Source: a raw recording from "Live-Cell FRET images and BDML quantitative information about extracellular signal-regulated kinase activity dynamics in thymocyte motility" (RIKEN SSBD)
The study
The authors use two-photon time-lapse imaging (840 nm) of T-lineage cells from Lck-EKAREV-NLS mice, which carry a nuclear FRET biosensor for ERK activity, in lymph node, explanted thymus and thymic slices. In overlay experiments, sorted thymocytes with or without MEK inhibitor pretreatment are seeded onto unlabelled C57BL/6 thymic slices.

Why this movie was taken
It is one of several recordings collected to compare the motility of inhibitor-treated and control thymocytes; the two groups were recorded on different dates. Here CD4/CD8 double-positive cells had U0126 (10 µM, 15 min) before seeding and were imaged within 5 h, in the cortex. Green is CFP + FRET; labelled cells are few, smooth green discs about 5-7 µm across, sometimes dim. Magenta is red-channel autofluorescence; blue is probably collagen second harmonic (channel identities inferred). White or magenta bodies (dendritic cells according to the paper) and small green specks are inferred to be host autofluorescence. Colour and brightness do not report ERK activity. Maximum projection of 10 planes 3 µm apart, so cells can enter or leave in depth; drift is uncorrected. Field 145 µm; 40 frames about 32.8 s apart, 0 to 21.3 min.

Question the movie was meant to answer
How do double-positive thymocytes pretreated with a MEK inhibitor behave in the thymic cortex, and do they move?

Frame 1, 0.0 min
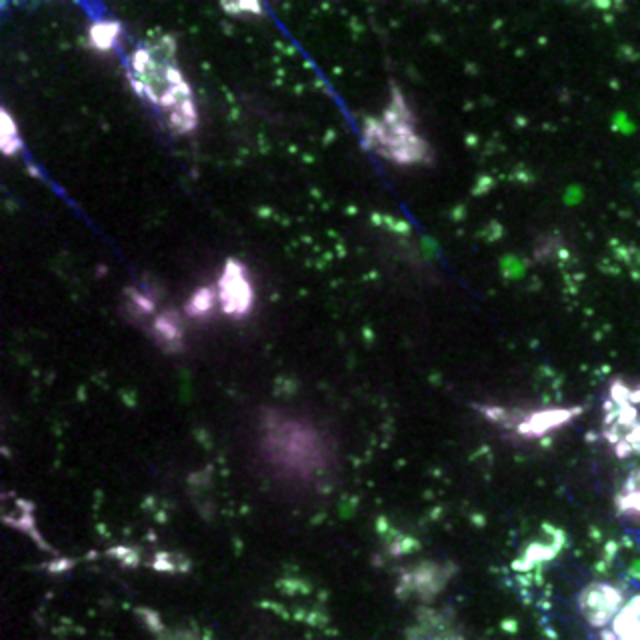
The cortex is where CD4/CD8 double-positive thymocytes test their new T-cell receptors against self-peptide-MHC, displayed mainly by cortical epithelial cells. In other work, thymocytes move at about 6-8 µm/min before positive selection and 12-16 µm/min after it [PMC4528182]. Receptor engagement signals through Ras, Raf, MEK and ERK, and strong engagement arrests them within minutes as calcium rises [PMC3660248]. U0126 blocks MEK and so should keep ERK from being activated. The experiment asks how cells crawl with that arm suppressed, although the drug is reversible and its effect may fade over the hours after seeding.

The seeded thymocytes are sparse: about half a dozen smooth, rounded discs, several of them grouped near the far end of a thin, probably collagenous fibre and others scattered through the tissue. EKAREV-NLS marks the nucleus, which nearly fills such a small cell, so leading edges and uropods would go unseen. A few discs are dim, probably lying deeper or expressing less sensor.

The host slice supplies the surroundings. Large granular or elongated autofluorescent cells, dendritic cells according to the paper, sit along fibres and between the thymocytes, while fine autofluorescent specks fill tissue whose epithelium and resident thymocytes are unlabelled. One frame cannot tell crawling thymocytes from arrested ones, and round nuclei do not settle it.

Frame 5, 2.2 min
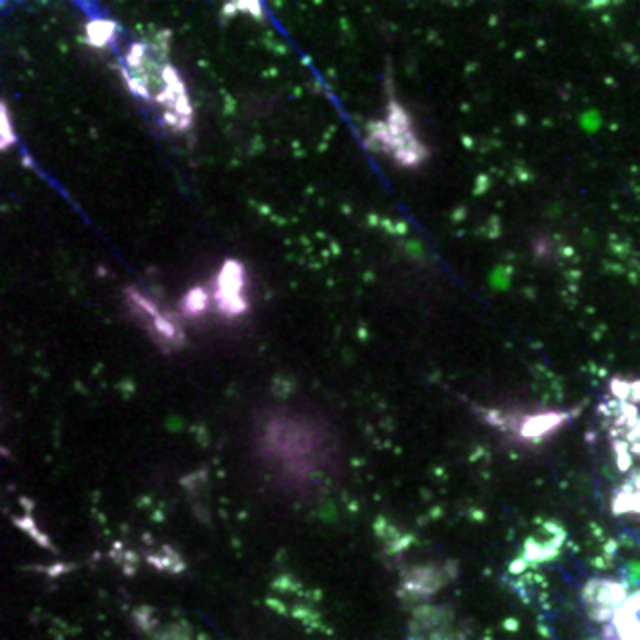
Double-positive thymocytes crawl despite MEK-inhibitor pretreatment, though unequally. Relative to the nearly stationary host specks, the outermost cell of the group beyond the fibre advances about 7 µm in 2.2 min, roughly 3 µm/min. Its neighbour travels at about 5 µm/min until 1.6 min, then almost vanishes at once, probably by moving out of the imaged depth. Near the fibre end, the brighter cell nets about 2 µm/min and its dim companion slightly less. A dim cell across the cortex makes most of its move within the first half minute, then slows, suggesting stop-and-go crawling.

The brighter slow cell's nucleus lengthens around 1.1 min and rounds up again by 1.6 min, consistent with brief squeezing or traction through crowded tissue. In that same frame a faint autofluorescent host body beside it points a thin process at the cell, then pulls together by 1.6 min. This may be a brief touch, perhaps dendritic probing, but the projection could simply overlay cells at different depths. Actomyosin crawling probably persists after pretreatment, though residual ERK block is not measured here. Without the control recording, this cannot show whether the inhibitor altered speed. The larger host cells reshape slightly but hold position.

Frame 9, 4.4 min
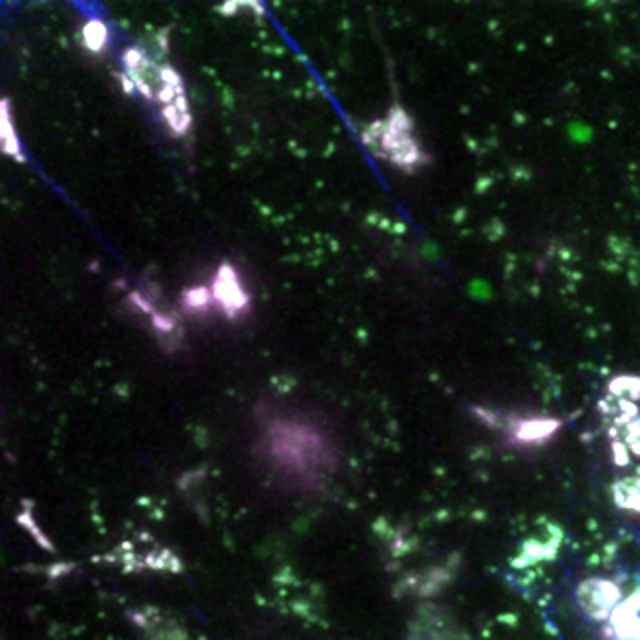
The drug-pretreated thymocytes keep crawling, and the order of pace reverses because the leader slows, so pace looks like a changing state rather than a fixed property of each cell. Against nearly stationary host specks, the outermost cell slows to about 1.5 µm/min. The brighter cell near the fibre end keeps its average of about 2 µm/min, but unevenly: it stays almost in place from 2.7 to 3.8 min, then advances about 3 µm in the last half minute. Its dim neighbour steps, pauses and turns partly back, so its path is roughly twice its net displacement of 3-4 µm.

Pauses and turns would suit local sampling of epithelial surfaces, but crowding could cause them too, and epithelial contacts cannot be seen. They also persist after pretreatment, so a pause need not mean an ERK-dependent stop signal.

In the lower cortex, one dim cell travels about 7 µm, mostly between 2.7 and 3.8 min. Another moves at least 3 µm, then fades by 3.8 min, probably leaving the imaged depth. Host dendritic-like cells stay anchored while their thin processes change subtly.

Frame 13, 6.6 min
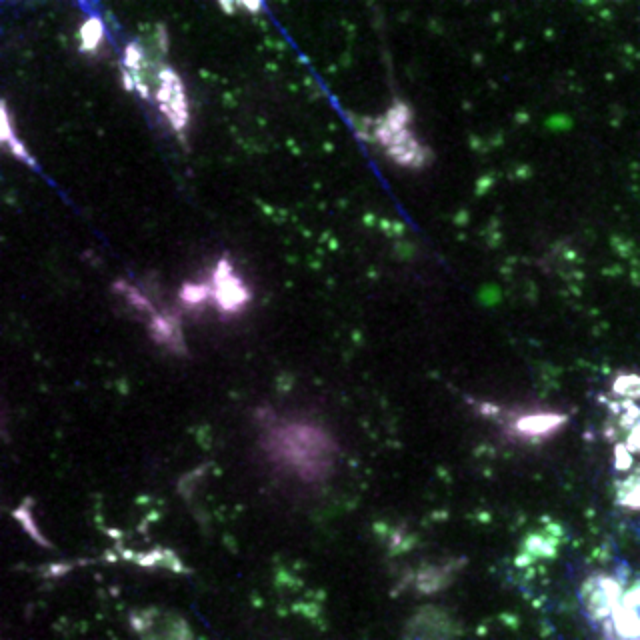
The thymocytes keep alternating between slow and fast phases, which strengthens the view that pace is a changing state in each cell. The outermost cell barely moves at first, then speeds up to 4-5 µm/min, travelling roughly 5-6 µm overall; by 6.6 min its nucleus is stretched along its path, probably as the cell pulls and squeezes through tightly packed neighbours.

The brighter cell near the fibre end carries on about 1.5 µm along its earlier heading, then reverses and retraces about 4 µm over the next minute before slowing. Its dim neighbour heads the opposite way until 6.0 min and then turns partly back. The pair therefore separates from about 14 to 21 µm, so they are not following a shared direction or the fibre.

The dim lower-cortex cell advances a few micrometres and by 6.6 min is only a faint smear, probably near the edge of the imaged depth. Autofluorescent host cells hold position but rearrange their granules and thin processes, so they are probably alive.

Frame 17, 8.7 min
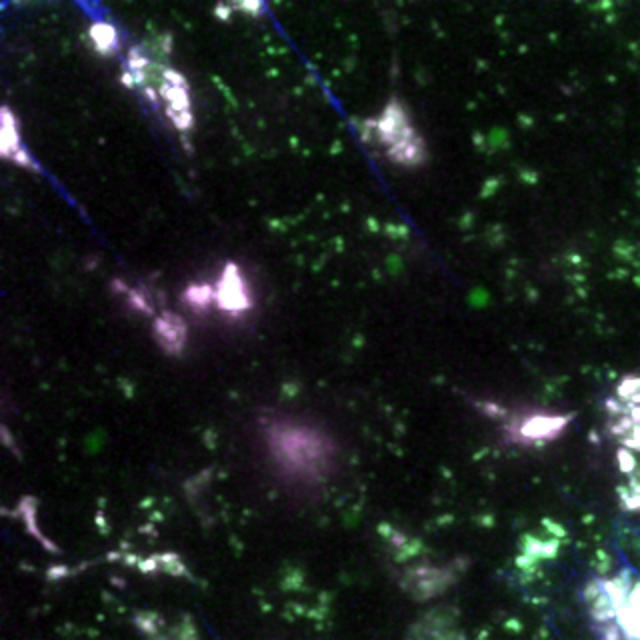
The outermost thymocyte switches into a clear run, the fastest sustained movement of any tracked cell so far. It covers only about 2 µm in the first half minute, then 4-5 µm in each half minute after that. That totals roughly 15 µm relative to host specks, peaking near 8-9 µm/min. Its nucleus starts stretched, becomes angular, and is nearly round by 8.7 min, fitting a soft nucleus deformed by actomyosin forces and crowded neighbours. Pretreatment therefore does not prevent fast crawling, though whether ERK is still blocked remains unknown.

The two cells near the fibre end stay slow, each gaining about 3-4 µm. The dim one steps and turns within the first minute, then almost pauses. They no longer separate, staying about 21 µm apart.

A dim thymocyte appears in the opposite lower cortex at 8.2 min, probably arriving from another depth. If it is the same cell at 8.7 min, it moved about 8 µm in half a minute. Elsewhere in the lower cortex a faint disc stays visible near the earlier smear and creeps about 4 µm, so that cell may not have left the stack. A nearby elongated host cell rounds up at one end, showing active reshaping.

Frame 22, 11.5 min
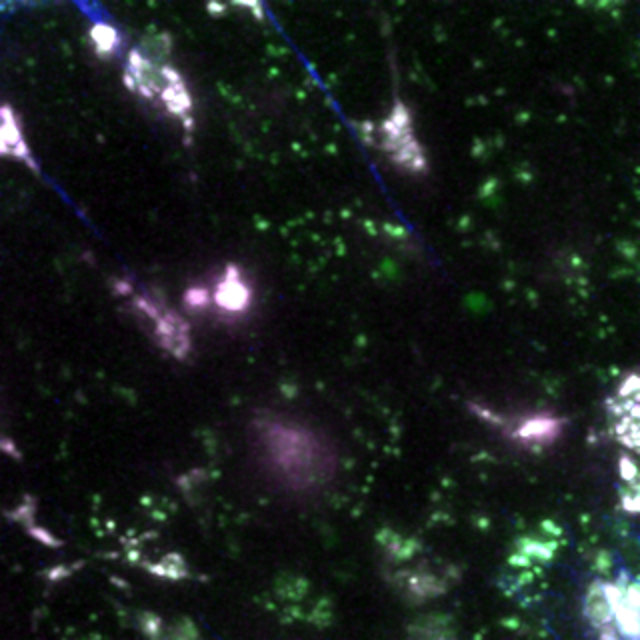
The thymocytes split again into runners and near-stationary cells, consistent with stop-and-go crawling after MEK-inhibitor pretreatment. The outermost cell keeps going but no longer at its earlier peak. It travels roughly 13-14 µm in 2.7 min, about 5 µm/min, and dims strongly by 11.5 min, probably as it moves toward the edge of the imaged depth. The lower-cortex newcomer covers about 8 µm from 8.7 to 9.8 min on a nearly straight path, so the 8 µm step suggested earlier is plausible for this cell. It is gone by 10.4 min, probably into another plane.

The two cells near the fibre end mostly jitter, each netting only 1-2 µm. Slow and fast crawlers thus coexist in the same cortex, which argues against a uniform drug effect or tissue-wide arrest; local contacts or crowding may matter more. Nearby, an autofluorescent host cell changes from a wedge to a rounder body, and another's thin processes remodel, while both stay anchored.

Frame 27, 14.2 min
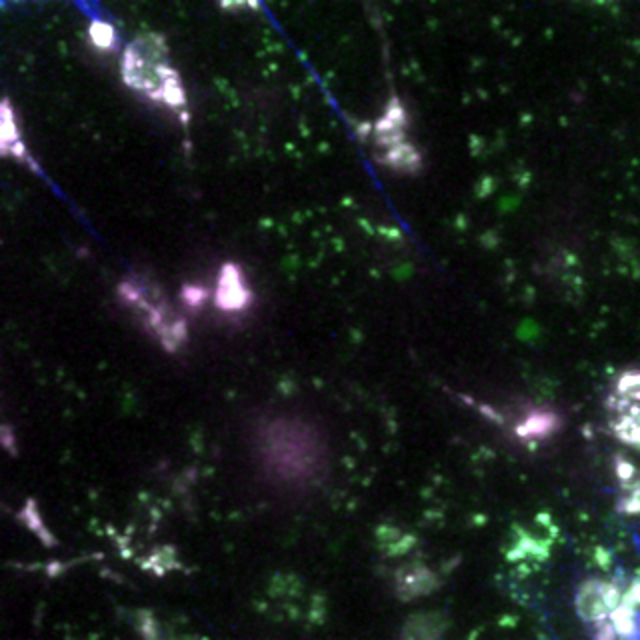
The thymocytes trade roles again: a long-slow cell starts to run while the former runner slows, direct evidence that one pretreated cell can leave near-arrest and crawl fast. The brighter cell near the fibre end moves only 1-2 µm in the first half minute, then accelerates to about 8 µm/min while curving onto a new heading. It nets about 14 µm, so its earlier stalling was reversible; release from a contact or from crowding are both possible triggers. Its dim neighbour nets only 3-4 µm, and the pair separates to about 31 µm.

The outermost cell, if it is the same one, brightens again and slows to about 2 µm/min, so its earlier dimming was not an exit. Another dim thymocyte becomes visible near the bright host bodies by about 12.0 min, probably arriving in depth. It crawls about 6-7 µm and then nearly stops by 14.2 min, so it too switches state. A further one appears in the open cortex at 13.7 min and hardly shifts in the half minute that follows.

An elongated host cell lengthens a thin beaded process to nearly 20 µm while its opposite tip retracts, consistent with dendritic-like probing from an anchored body.

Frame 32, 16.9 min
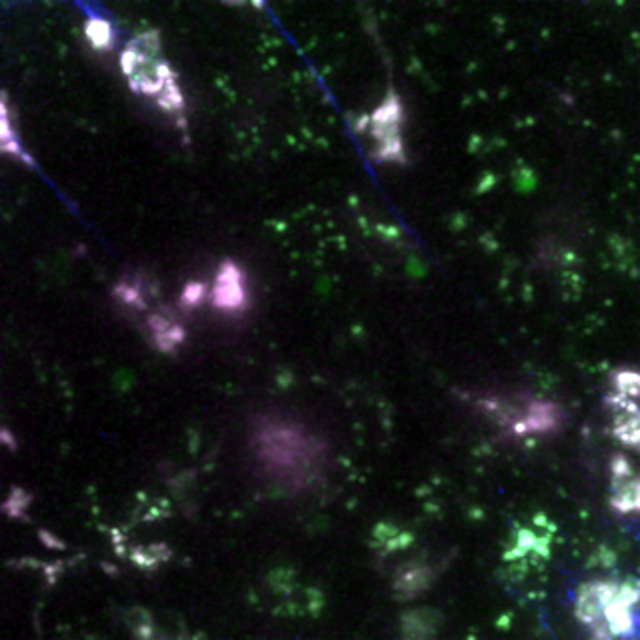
Movement now spreads through the sparse population. The dim cell between the bright host bodies and the fibre end starts from a near-standstill, then heads away steadily, partly undoing its earlier approach and netting about 9 µm at roughly 3 µm/min, so its stop was a passing state. The recent arrival in the open cortex also gets going: it covers about 7 µm, then turns partly back in the last half minute.

The recent runner, near the host cell with the beaded process, slows to about 3 µm/min with a brief reversal. It dims by 16.4 min and is essentially gone at 16.9 min, probably by moving out of the imaged depth. The cell beyond the fibre travels 6-7 µm and brightens, perhaps by moving fully into the stack, while the cell at the fibre tip wanders but nets only about 3 µm.

These unsynchronised changes fit locally controlled crawling, but neither contacts nor ERK activity can be read here. The anchored beaded host cell briefly shows a second, short process, and its body grows more diffuse.

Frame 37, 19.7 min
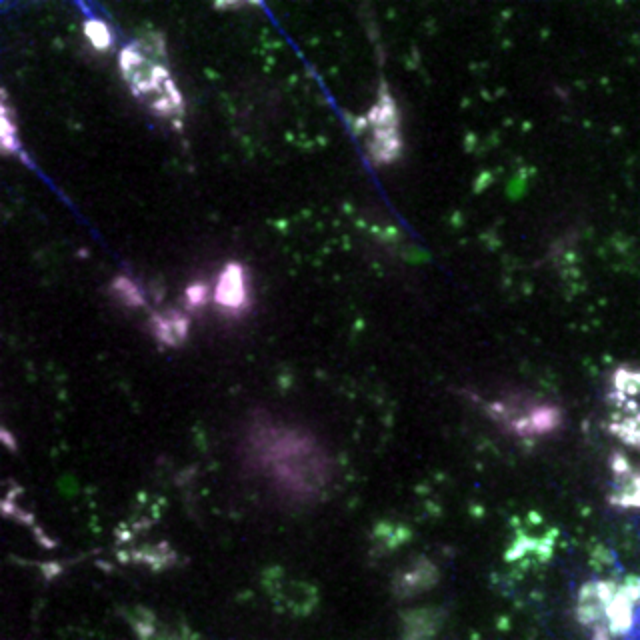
One drug-pretreated thymocyte breaks into the longest sustained run so far. This is a recent arrival in the open cortex, which had been creeping at a few micrometres per minute and had just turned partly back. It now travels about 27 µm on a nearly straight path, averaging roughly 10 µm/min, with about 7 µm in most half minutes (near 13 µm/min) and one slower half minute ending at 18.0 min. Its nucleus is then stretched and narrow, and rounds up as speed returns, consistent with squeezing through a tight gap between unlabelled neighbours. Pretreatment therefore leaves room for fast, persistent crawling, although the drug may have partly worn off.

The other cells do not join in. The one beyond the fibre doubles back about 5-6 µm along its earlier path, then turns again and recovers about 3 µm. The cell at the fibre tip nets only about 3 µm as its nucleus elongates, so nuclear stretching need not accompany rapid travel. The dim cell near the bright host bodies moves about 6 µm, then fades after 18.6 min, probably leaving the imaged depth.

Near the end of the runner's path, a compact host body stretches into a beaded strand, probably a dendritic cell extending.

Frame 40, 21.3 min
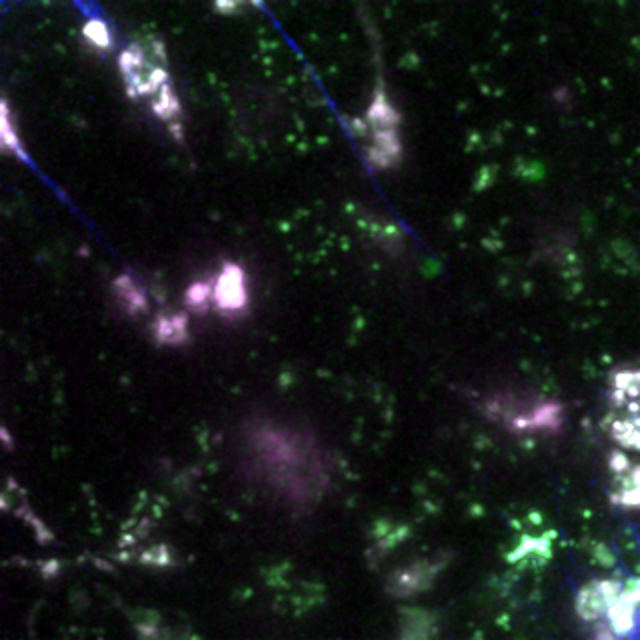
The sustained run ends, while the two thymocytes beside the fibre pick up again after a pause. The runner moves only about 1 µm by 20.2 min, its nucleus lengthening. It is gone from that spot by 20.8 min; a faint glow beside the beaded host strand may be the same cell, but it could equally have left the imaged depth, so contact with the strand is unproven.

The cell at the fibre tip stays put with a flattened nucleus, then advances about 3 µm in half a minute and rounds up as it slows. This sequence suggests a nucleus held up in a tight space and then freed. The cell beyond it also starts slowly, netting about 5 µm. Nearby host cells rearrange granules and thin processes without relocating.

Over 21 minutes, pretreated double-positive thymocytes clearly move, switching individually between near-arrest and runs of up to about 10 µm/min. Whether MEK inhibition altered that pattern needs the control recordings and an ERK readout.

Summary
Double-positive thymocytes crawl through a cortex packed with unlabelled epithelium and resident thymocytes. In other work strong T-cell-receptor engagement arrests them within minutes as calcium rises [PMC3660248]; whether the MEK-ERK arm also sets their pace is what the inhibitor probes. Here, sparse pretreated cells, seen only by their nuclei, moved in unsynchronised stop-and-go fashion. From 0 to 6.6 min the cells around the fibre mostly crept, with sustained phases of 3-5 µm/min. Between 6.6 and 11.5 min the outermost cell ran, peaking near 8-9 µm/min, while two cells by the fibre end netted only a few micrometres. By 14.2 min one of those slow cells was running and the former runner, if it was the same cell, had slowed. From 16.9 to 19.7 min another cell, which had only crept since it appeared at 13.7 min, covered about 27 µm, then stopped and was lost from view. Several nuclei stretched and rounded up again, probably as cells squeezed through tight spaces. Autofluorescent host cells stayed anchored while their processes remodelled.

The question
Yes, they move: MEK-inhibitor-pretreated double-positive thymocytes crawl in the cortex, individually alternating between near-arrest and runs averaging up to about 10 µm/min, with half minutes near 13 µm/min. Displacement against nearly stationary host specks shows this best at 6.6-11.5, 11.5-14.2 and 16.9-19.7 min; the 2.2-4.4 and 8.7-11.5 min intervals show the slow states. The movie answers "do they move" clearly but "how do they behave" only partly. Few cells are visible, depth changes break up tracks, and projection hides vertical movement, so true speeds may be higher. Whether inhibition changed motility is not answered: this movie contains no control and remaining ERK block was not measured. An untreated cortical recording from another date also holds cells that net only 2-5 µm in 7-8 min, so near-arrest alone is not a drug effect, and a few cells filmed on different dates cannot be compared for speed.

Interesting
1. A cell that had only crept made a long, nearly straight run (16.9-19.7 min). In other work, thymocytes speed up from 6-8 to 12-16 µm/min after positive selection and head toward the medulla [PMC4528182]; this run lies between those ranges. I am confident of the run, but not of its cause or direction relative to the medulla. Test: mark the medulla, stain for CD69 and CCR4, and block CCR4, which early selected double-positive cells express before CCR7 [PMC10325719].

2. Nuclei sometimes lengthened during slow phases and rounded up as movement resumed (about 18 and 20-21 min), suggesting that tight gaps help set pauses. This is moderately uncertain, with few examples. Test: label membranes and resident cells, image faster, and perturb myosin II or lamins.

3. Anchored host cells extended and withdrew processes, one beaded process reaching nearly 20 µm by 14.2 min. At 1.1 min a faint one pointed at a slow thymocyte while its nucleus was elongated. This could be dendritic-cell sampling or macrophage-like scavenging. The remodelling is clear, but cell identity and contact with thymocytes are not. Test: use CD11c and macrophage reporters with a thymocyte membrane dye, and score contacts against pauses and nuclear ERK FRET.

